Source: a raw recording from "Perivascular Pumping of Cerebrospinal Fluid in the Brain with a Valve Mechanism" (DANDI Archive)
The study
The authors use two-photon microscopy in living mice to image penetrating branches of the middle cerebral artery at two depths (0 and 100 µm), with whisker air puffs to study functional hyperemia, the blood-flow response to neural activity. They ask how arterial wall motion could move cerebrospinal fluid along the spaces around these vessels.

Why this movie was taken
It is one of many such recordings, not chosen for what it shows, and may be uneventful. Female C57BL/6JRj mouse 313, 87 days old, recording 6, cerebral cortex. Depth is 100 µm according to the session name; the file's stock description says 0 µm. One grayscale panel: FITC dye in the blood makes vessel lumens bright, so their width reports diameter; the wall and surrounding fluid are not labelled. The round profile near the centre is the artery in cross-section; other vessels lie around it. Baseline 0-30 s, air puffs 30-60 s (protocol timing), no stimulus 60-89 s. Each of 178 frames averages 57 raw frames (about 0.5 s), so heartbeat pulsation is not resolved. Contrast is fixed; motion and bleaching are uncorrected. Comb-like edges are a scan artefact. Scale not recorded; the view may be rotated or mirrored.

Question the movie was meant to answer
Does the artery's diameter at this depth change around whisker stimulation, and if so, when and how?

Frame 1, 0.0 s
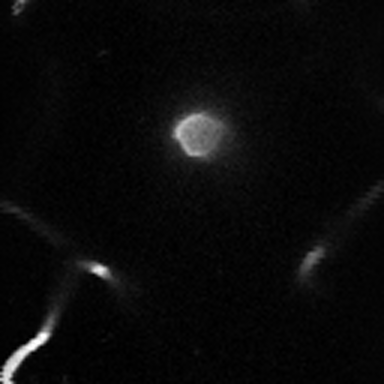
A penetrating branch of the middle cerebral artery carries blood from the brain surface down into the cortex, and here it is cut across its axis. Only the FITC-labelled plasma is visible, so the single layer or so of smooth muscle that sets the calibre, the astrocyte endfeet and the fluid-filled perivascular space all lie unseen in the dark surround. The lumen is brighter along much of its rim than in its core, probably because red cells, which exclude the dye, crowd the centre and leave a plasma-rich layer at the wall. The thin vessels around it, probably capillaries, show only where they cross the focal plane, and none comes close to the artery, as expected from the capillary-poor zone known around cortical arterioles.

In other work, whisker-driven neural activity relaxes arteriolar smooth muscle through signals such as nitric oxide, potassium and prostanoids, and the vessel widens within seconds. A widening wall would press on the surrounding fluid, which is the link to cerebrospinal fluid movement. The puffs come at 30 s, so this is resting tone: the lumen is open, nearly round and slightly angular. One frame cannot show whether that tone is steady; slow spontaneous vasomotion is common in such arteries, so the baseline must be judged over time.

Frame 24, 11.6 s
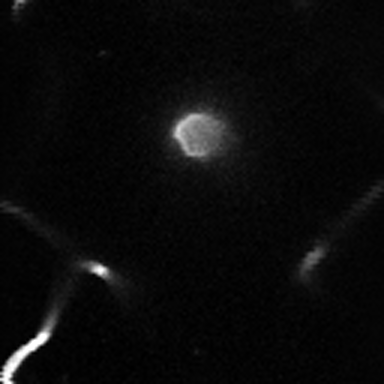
The artery holds a steady resting tone through the first 11.6 s. Its lumen keeps the same width and the same slightly angular outline, and any differences at its softer edge are no larger than the variation between neighbouring frames. The smooth muscle is therefore probably keeping a near-constant balance between contraction and blood pressure, with no visible slow vasomotion so far. Cycles of about 10 s or longer are common in such arteries, so this short stretch does not rule them out. The capillaries also stay in place and in focus, so tissue movement is small and a later change in width would be easier to trust.

The bright rim stays on the same side while the opposite edge remains diffuse. A cell-poor plasma layer alone should form a more even ring, so the earlier explanation needs qualifying: a tilted vessel or uneven optical scattering probably contributes.

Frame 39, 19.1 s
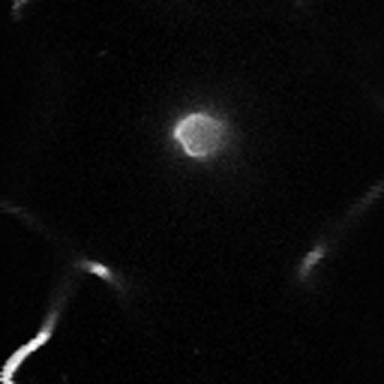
The artery keeps its resting calibre through 19.1 s, with the lumen the same width and its angular flank still in place. Slight changes in the sharpness of that flank and in the softer opposite edge come and go between neighbouring frames, so they are not evidence of the wall moving. The quiet stretch is now long enough to cover almost two cycles of the roughly 0.1 Hz vasomotion known in cortical arterioles, so a large oscillation at that rate is unlikely here. Slower drift, or changes of a few percent, could still be missed by eye.

The smooth muscle is therefore probably holding a stable, partly contracted tone, which would leave it room to relax when the puffs begin at 30 s. The capillaries hold their positions too, and the faintest one only flickers in brightness, perhaps from varying red-cell content or tiny focus shifts.

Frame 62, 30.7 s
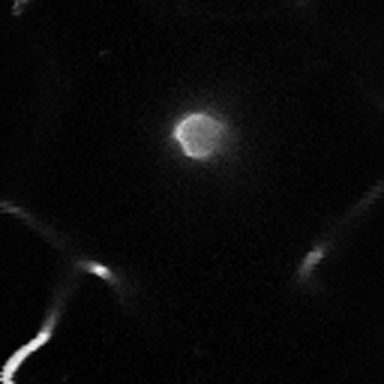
The artery reaches the start of whisker stimulation with its resting tone essentially unchanged. The lumen keeps its width and angular outline; its lower edge sits very slightly further out at 30.7 s, but that is close to the variation between frames and is not yet evidence of dilation. By the protocol the puffs began only about 0.7 s ago, and in other work cortical arterioles start to widen within about a second and peak several seconds later. The smooth muscle has therefore had little time to relax, and this frame says nothing about whether it will respond.

The faint capillary branch dims around 23–25 s and brightens from 26.7 s, before the puffs, so this is not a stimulus response. Its bright neighbours hold steady, which makes a shift in its ratio of red cells to plasma plausible, although a small focus change could affect this dim, probably out-of-plane segment most.

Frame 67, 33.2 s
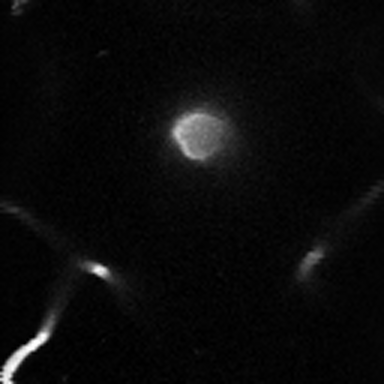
The artery appears to be starting to dilate, about 2–3 s after the puffs began by the protocol. Its lumen creeps wider from about 32.2 s, by 2–3%, and then reaches about 6% above rest at 33.2 s, against baseline scatter of less than 1%. The upper edge, lower edge and flank all sit further out while the capillaries barely shift, so this is widening rather than sideways tissue movement. The softer opposite edge is too diffuse to judge. The bright rim also softens slightly, either because the wall is moving during the exposure or through a small focus shift, so the change needs to persist to be convincing.

The timing fits functional hyperemia: in other work, active neurons and their neighbours signal smooth muscle to relax within a second or two, and blood pressure then pushes the wall outward. Here that relaxation is inferred. If the outer wall follows the lumen, it would begin displacing perivascular fluid, which remains unseen. The angular outline persists, so the wall is probably not yet fully relaxed.

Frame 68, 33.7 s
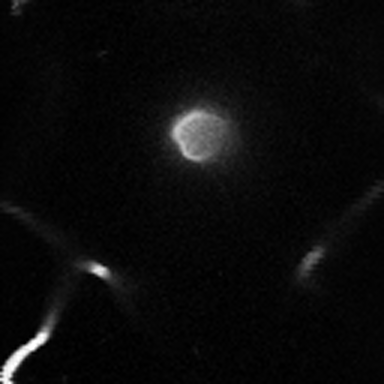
The artery is now dilating fast, about 3.7 s after the puffs began by the protocol. Its lumen goes from about 6% to about 12% wider than at rest in half a second, a step many times larger than the baseline scatter. The capillaries shift far less than the lumen edges move, which argues against sideways tissue movement. The widening of the previous half second has persisted and grown, so it was not produced by blur alone.

The wall moves outward on all its sharp sides together. The angular flank travels nearly as far as the upper and lower edges and keeps the angular shape it had at rest, without becoming more indented. Smooth muscle is therefore probably relaxing around the whole circumference rather than on one side, and the flank's angle looks like a fixed feature of this vessel or of its attachment to the tissue. Such a rapid expansion is the moment when the wall would push hardest on perivascular fluid, if its outer surface follows the lumen.

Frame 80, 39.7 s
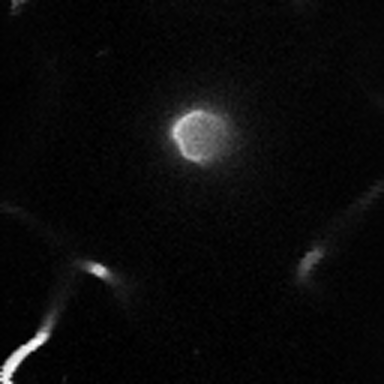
The artery dilates in two waves rather than reaching a plateau. Its lumen continues to widen to about 16% above rest at 35.2 s, sags to about 11% by 38.2 s, and is growing again at 39.7 s, about 14% above rest and nearly 10 s into the puffs by the protocol. Upper edge, lower edge and flank move in and out together, so this is a real change of calibre and not drift.

Smooth muscle has therefore relaxed, regained part of its tone and begun to relax again while the stimulus should have stayed on. In other work in awake mice, arterioles peak within about 5 s of whisker puffing and then widen further when puffing is kept up, a late phase that depends on astrocyte calcium (PMC9780254). The second rise here could be that phase, although arousal or vasomotion would look the same. Any push on perivascular fluid would have eased during the sag and resumed with the second rise.

The faint capillary branch is dimmer again in the later part of this stretch. It also dimmed before the puffs, so this is not evidence of a stimulus response.

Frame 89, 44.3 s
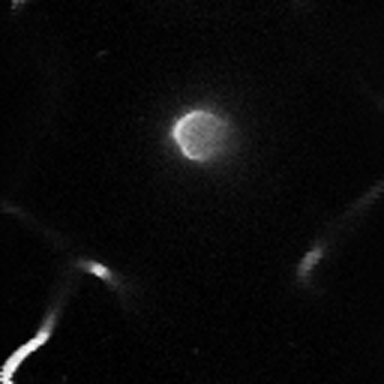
The artery reaches a second, larger dilation and then gives back much of it, although the puffs should continue until 60 s by the protocol. Its lumen keeps widening from 39.7 s to about 19% above rest at 41.2 s, exceeding the first peak, then narrows to about 12% by 44.3 s. The upper edge, lower edge and flank all move outward and then inward together. The neighbouring vessels shift by only a few percent of the lumen's width, so neither sideways tissue movement nor noise explains the change.

A second peak above the first fits the larger late phase seen with prolonged whisker puffing in other work (PMC9780254), but there it was an average over many trials and built up progressively. Here it lasts only a few seconds. Smooth muscle is now probably regaining tone, as neurons adapt to repeated puffs, dilator signals fade or slow vasomotion turns toward constriction. If the outer wall follows the lumen, the perivascular space would be narrowest near 41 s and would now begin to reopen, drawing fluid back, but that is unseen.

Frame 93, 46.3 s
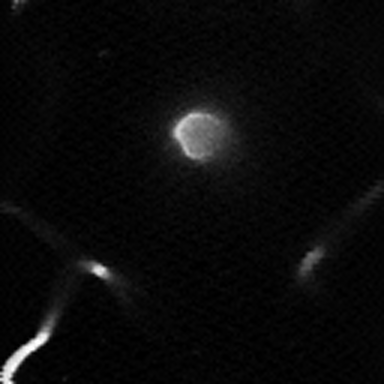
The artery keeps narrowing while the puffs should still be running by the protocol. Its lumen falls from about 12% to about 6% above rest between 44.3 and 46.3 s, so roughly two thirds of the peak dilation near 41 s has now gone. The upper edge, lower edge and flank all draw inward. Opposing edges closing together fit a shrinking lumen better than sideways drift. Faint capillary segments change slightly in visibility, so a small focus shift may contribute.

The flank keeps about the same faint angle it had at rest, so it gives no sign that one side of the wall is contracting more than the rest. Smooth muscle is probably regaining tone around the vessel, as neural drive adapts or slow vasomotion enters its constricting phase; a fall of this kind cannot separate these. The lumen has not returned to its resting width, so some relaxation persists. If the outer wall follows, the perivascular space would widen and could draw fluid back.

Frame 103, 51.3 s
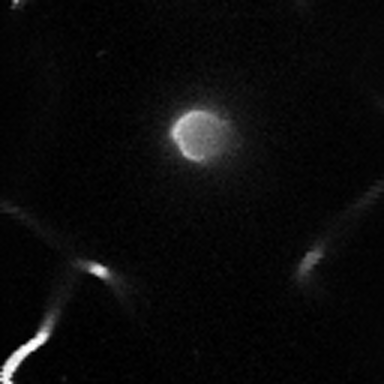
The artery stops narrowing and then dilates again, with the puffs still running by the protocol. Its lumen stays about 5–6% wider than at rest from 46.3 to 50.3 s, so it had not fully recovered its tone. By 51.3 s it has jumped to about 13%, with the upper edge, lower edge and flank all moving outward. The capillaries shift far less, so sideways tissue motion cannot explain opposing edges separating. The step is many times the baseline scatter, though with one wide frame a focus change cannot be fully excluded.

Smooth muscle has probably relaxed again within about a second. This weakens my earlier idea of adaptation at 46.3 s: a lasting fade of neural drive would not by itself bring the width back. Slow vasomotion, or a fresh burst of neural activity or arousal, fits better, though none is measured here. Counting the two earlier peaks, this is the third rise since the puffs began; they started at roughly 33, 39 and 50–51 s, so the spacing is uneven. If the outer wall follows, perivascular fluid would be pushed again.

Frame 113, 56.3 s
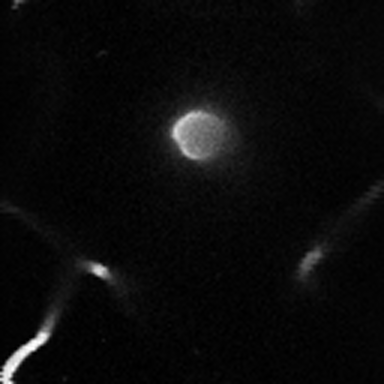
The artery completes its renewed dilation and then gives back about half of it while the puffs should still be running. Its lumen goes on widening to about 18% above rest at 52.3 s, so the rise at 51.3 s was not a single-frame focus artefact. It then narrows steadily, to about 14% by 53.8 s and 10% by 56.3 s. The lower edge, upper edge and flank all retreat. The capillaries shift by only a small fraction of this, so edges closing from several sides fit smooth muscle regaining tone better than tissue drift.

The rise took about 2 s, whereas the fall is slower and not yet complete. Fast opening and slow closing would suit a brief burst of dilator signal followed by gradual recovery of tone, more than a smooth vasomotion cycle. The three peaks so far, near 35, 41 and 52 s, are about 6 and 11 s apart, so the rhythm is not regular. Fluctuating neural drive or arousal, perhaps combined with vasomotion, is plausible. Any push on perivascular fluid would probably now be reversing.

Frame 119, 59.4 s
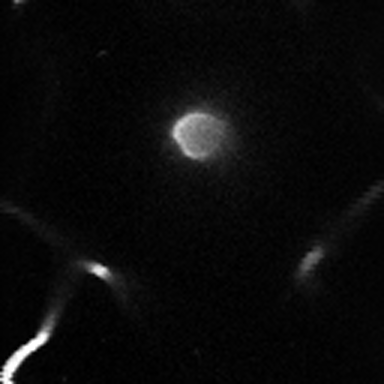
The artery keeps slowly narrowing, and most of the dilation that peaked near 52 s has gone before the puffs end at 60 s by the protocol. Its lumen falls from about 10% to about 6% above rest between 56.3 and 59.4 s. The upper edge stays put until about 57.3 s, then draws in by 58.4 s, while the lower edge and flank retreat more gradually. The bright capillaries barely shift, although slight changes in the faint branches leave room for a small focus shift.

The lumen levels out close to the width it held before the last rise, at 46–50 s, and not at its resting width. Smooth muscle therefore seems to return to a partly relaxed floor between peaks while the puffs continue, with shorter dilations riding on top. Fading neural drive or a vasomotor downswing could produce the fall. Because this narrowing starts before the puffs stop, a smaller lumen just after 60 s could not by itself be credited to stimulus offset.

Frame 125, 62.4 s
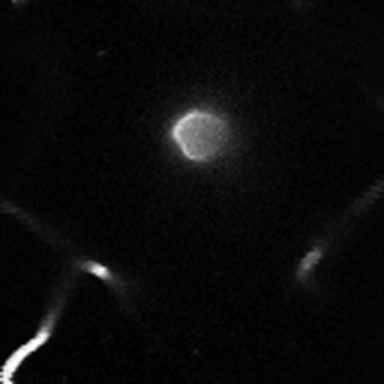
The artery stays narrow as the puffs end at 60 s by the protocol, still about 6% wider than at rest, then begins to widen about 2 s later. Its upper and lower edges barely move through 61.4 s. At 61.9 s they start outward, and at 62.4 s the lumen is about 9% above rest, with both edges and the flank further out. The capillaries shift very little, so tissue drift does not explain opposing edges separating, but the step is still small and a focus change remains possible.

The narrowing had therefore levelled off before smooth muscle apparently relaxed again. Loss of whisker drive would be expected to let tone return, so this step does not look like simple recovery. Vasomotion, arousal or a neural response to stimulus offset could each cause it, and none is measured. In other work, awake mice often run when whisker puffs start and again when they stop (PMC9780254), so the end of the puffs can itself be an arousing event. If the widening holds, the wall would probably push on perivascular fluid without the puffs.

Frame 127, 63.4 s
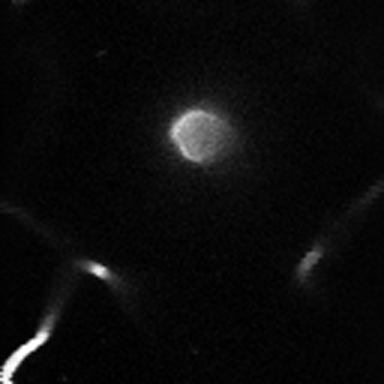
The artery dilates clearly 2.4–3.4 s after the puffs ended by the protocol, so the step at 62.4 s was not a one-frame focus artefact. Most of the growth comes in the next half second, taking the lumen to about 13% above rest, where it stays through 63.4 s. The upper edge, lower edge and flank all move outward by similar amounts. The capillaries shift far less, so smooth muscle relaxation explains this better than tissue drift, although the rim and the fainter left branch soften, so slight defocus may exaggerate it.

The lag resembles the 2–3 s delay after puff onset, which would suit a response to stimulus offset, neural or through arousal. However, the artery also dilated near 39 and 51 s without any protocol change, so irregular vasomotion or spontaneous arousal remains possible. The four rises began about 6, 11 and 11 s apart. The last two gaps are close to the period of vasomotion, the first is not, so a rhythm started by the stimulus can be neither shown nor dismissed. If the outer wall follows, it would now push on perivascular fluid without whisker stimulation.

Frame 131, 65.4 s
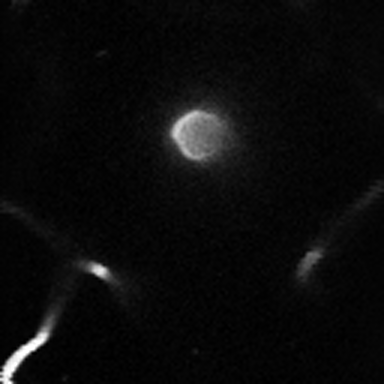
The artery peaks briefly and then gives back about half of its post-stimulus widening, so this fourth rise is short. Its lumen is widest, about 14% above rest, at 63.4–64.4 s, and has fallen to about 10% by 64.9–65.4 s. The upper edge, lower edge and flank all draw inward by similar amounts. The capillaries barely shift, which fits smooth muscle regaining tone. A small focus shift may have exaggerated the peak, when the rim was softer.

The lumen is still clearly wider than at rest, and wider than the 6% floor it held just before this rise. Such a short widening could be an offset response or a passing arousal or vasomotor event. The narrowing may include recovery from stimulation, but similar narrowing occurred during the puffs, so timing alone cannot show that. The flank looks more indented for a single frame at 64.9 s and not at 65.4 s, within the range seen at rest, so it says nothing about local tone. If the outer wall follows the lumen, perivascular fluid could now return.

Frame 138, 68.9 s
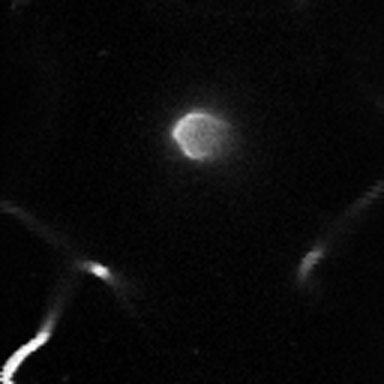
The artery gives back more of its fourth dilation and then levels off, 6–9 s after the puffs ended by the protocol. Its lumen falls from about 10% to about 7% above rest, mostly by 67.4 s, and changes little more through 68.9 s. This time the lower edge and flank do most of the retreating while the upper edge moves less. The bright capillaries barely shift, so smooth muscle regaining tone remains the best explanation.

The diffuse far side and a faint capillary extension vary from frame to frame while the sharp edges hold, so they are poor guides to calibre; a small focus shift in a tilted vessel could explain them. The lumen has come back close to the partly relaxed width it held between peaks during the puffs, not to its resting width. The levelling fits tone settling after the puffs, but the artery also paused at this width before re-widening, so lasting recovery is not yet shown. Any return of perivascular fluid would probably have slowed.

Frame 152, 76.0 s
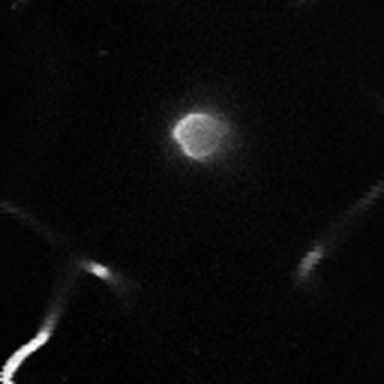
The artery narrows slowly from 68.9 to 76.0 s, reaching 16 s after the puffs ended by the protocol without another dilation. Its lumen goes from about 7% to about 4.6% above rest, a drift too gentle to see between neighbouring frames but clear over the whole stretch. The upper edge accounts for most of it, and the lower edge and flank move less. The diffuse far side stays too variable to interpret. The capillaries barely shift.

This quiet stretch already outlasts the pause of roughly 4–5 s that preceded each of the last two rises. Smooth muscle is therefore probably regaining tone gradually, without new dilator bursts, rather than having already settled. The slow tail contrasts with the 2 s rises and suggests that the drive to relax has stopped and that the wall is tightening at its own pace. The lumen has not yet reached its pre-puff width. Any return of perivascular fluid would probably be slow now.

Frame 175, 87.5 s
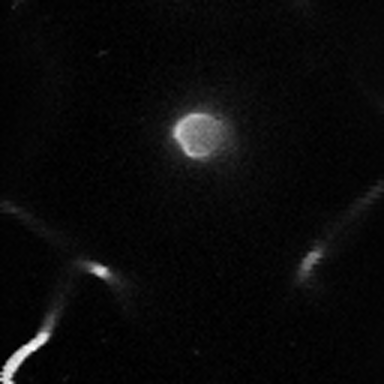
The artery finishes most of its slow recovery by about 80 s and then holds near a new steady width through 87.5 s, more than 27 s after the puffs ended by the protocol. Its lumen falls from about 4.6% to 2–3% above rest around 80 s and afterwards wanders between about 2 and 5%, with no further dilation of the earlier kind. The upper edge and flank are almost back at their resting positions, while the lower edge stays slightly further out. The capillaries stay nearly in place, and their faint branches only flicker.

About 25 s have now passed since the last rise began, much longer than the gaps of about 6, 11 and 11 s between the earlier ones. With a quiet baseline before the puffs and quiet now, clustering around stimulation makes whisker-driven relaxation of smooth muscle more likely than ongoing spontaneous vasomotion alone, although arousal caused by the puffs could contribute. One trial cannot settle this, nor explain why the response fluctuated. Slow wall-driven movement of perivascular fluid would probably be small now; heartbeat-driven movement is unresolved here.

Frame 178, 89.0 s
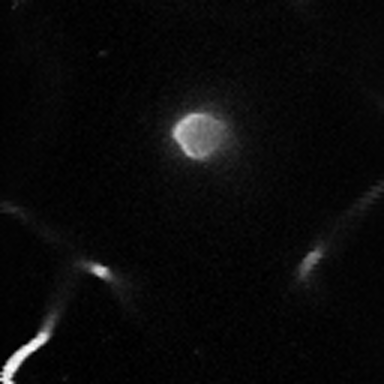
The artery ends the recording with nearly all its tone regained, 29 s after the puffs ended by the protocol. Its lumen averages about 3% wider than before the puffs over the last several seconds. That is several times the baseline scatter, so recovery is close but not complete. At 89.0 s the lower edge sits marginally further out while the upper edge stays put, within the usual variation. The capillaries stay nearly in place, and the faint branches and extension only vary in visibility, consistent with changing red-cell content or small focus shifts.

Over the whole trial, the artery responded strongly at this depth: smooth muscle relaxed within about 2–3 s of puff onset, and calibre then peaked four times, about 16% above rest at 35 s, 19% at 41 s, 18% at 52 s and 14% at 63–64 s. Between the later peaks it never fell below about 5% above rest, and from about 67 s it narrowed slowly. This is one trial, so arousal or vasomotion cannot be excluded as contributors, and any matching movement of perivascular fluid remains inferred.

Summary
This penetrating artery carries blood down into the cortex, and its calibre depends on unlabelled smooth muscle working against blood pressure. FITC-labelled plasma shows only the lumen, so muscle tone and perivascular fluid movement are inferred. The artery kept a steady tone until the puffs began at 30 s, with scatter below 1%. It widened steeply from about 32.7 s to 16% above rest at 35.2 s, sagged to 11% at 38.2 s, and rose to its largest width, 19%, at 41.2 s. It then narrowed to 5–6% above rest at 46–50 s, dilated to 18% at 52.3 s, and fell back to 6% before the puffs ended. A fourth rise began near 62 s and reached about 14% at 63–64 s. From about 67 s it narrowed slowly, from 7–8% to about 3% above rest by 80 s, where it stayed.

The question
Yes, the artery's diameter changes around whisker stimulation at this depth (100 µm by the session name). Dilation begins 2–3 s after puff onset, which fits functional hyperemia. It then fluctuates in four peaks of 14–19% on a raised floor of about 5–6%, the last of them after the puffs, and recovers slowly and almost completely by the end. Opposing edges separate and close together, while neighbouring vessels shift by only a few percent of the lumen's width, so tissue drift does not explain it. A second recording at this depth in the same mouse, apparently of the same artery, also dilates 3–4 s after puff onset and peaks several times. One trial without arousal or neural measurements cannot establish the cause.

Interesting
1. The artery dilates in separate waves during continuous puffing, with peaks near 35, 41 and 52 s. In other work, prolonged whisker puffing gives an early peak and a later, astrocyte-dependent rise (PMC9780254); fluctuating neural drive, arousal or vasomotion could also do it. In the same-mouse deep recording the peaks fall near 35, 44, 52 and 63 s, so the last two recur within about half a second, which suits events tied to the stimulus better than free-running vasomotion. I am sure the waves are real, unsure of the cause. Neural and astrocyte calcium imaging with pupil and whisker tracking would test it.

2. The artery re-dilates about 2 s after the puffs end, and does so in the second deep recording as well, but a surface recording from the same mouse shows no such peak. Awake mice often run when whisker puffs stop (PMC9780254), so an offset or arousal response is plausible. I have moderate confidence. Varying puff duration, so that the end falls at different times, would separate this from a rhythm.

3. The artery opens within about 2 s but closes over many seconds and ends about 3% wider than it began. Smooth muscle may recover tone slowly, so the wall would push perivascular fluid out faster than it lets it return. I am confident of the lumen's asymmetry, but the fluid movement is a guess. Longer recordings with a labelled wall and perivascular space, and no-puff controls, would test it.

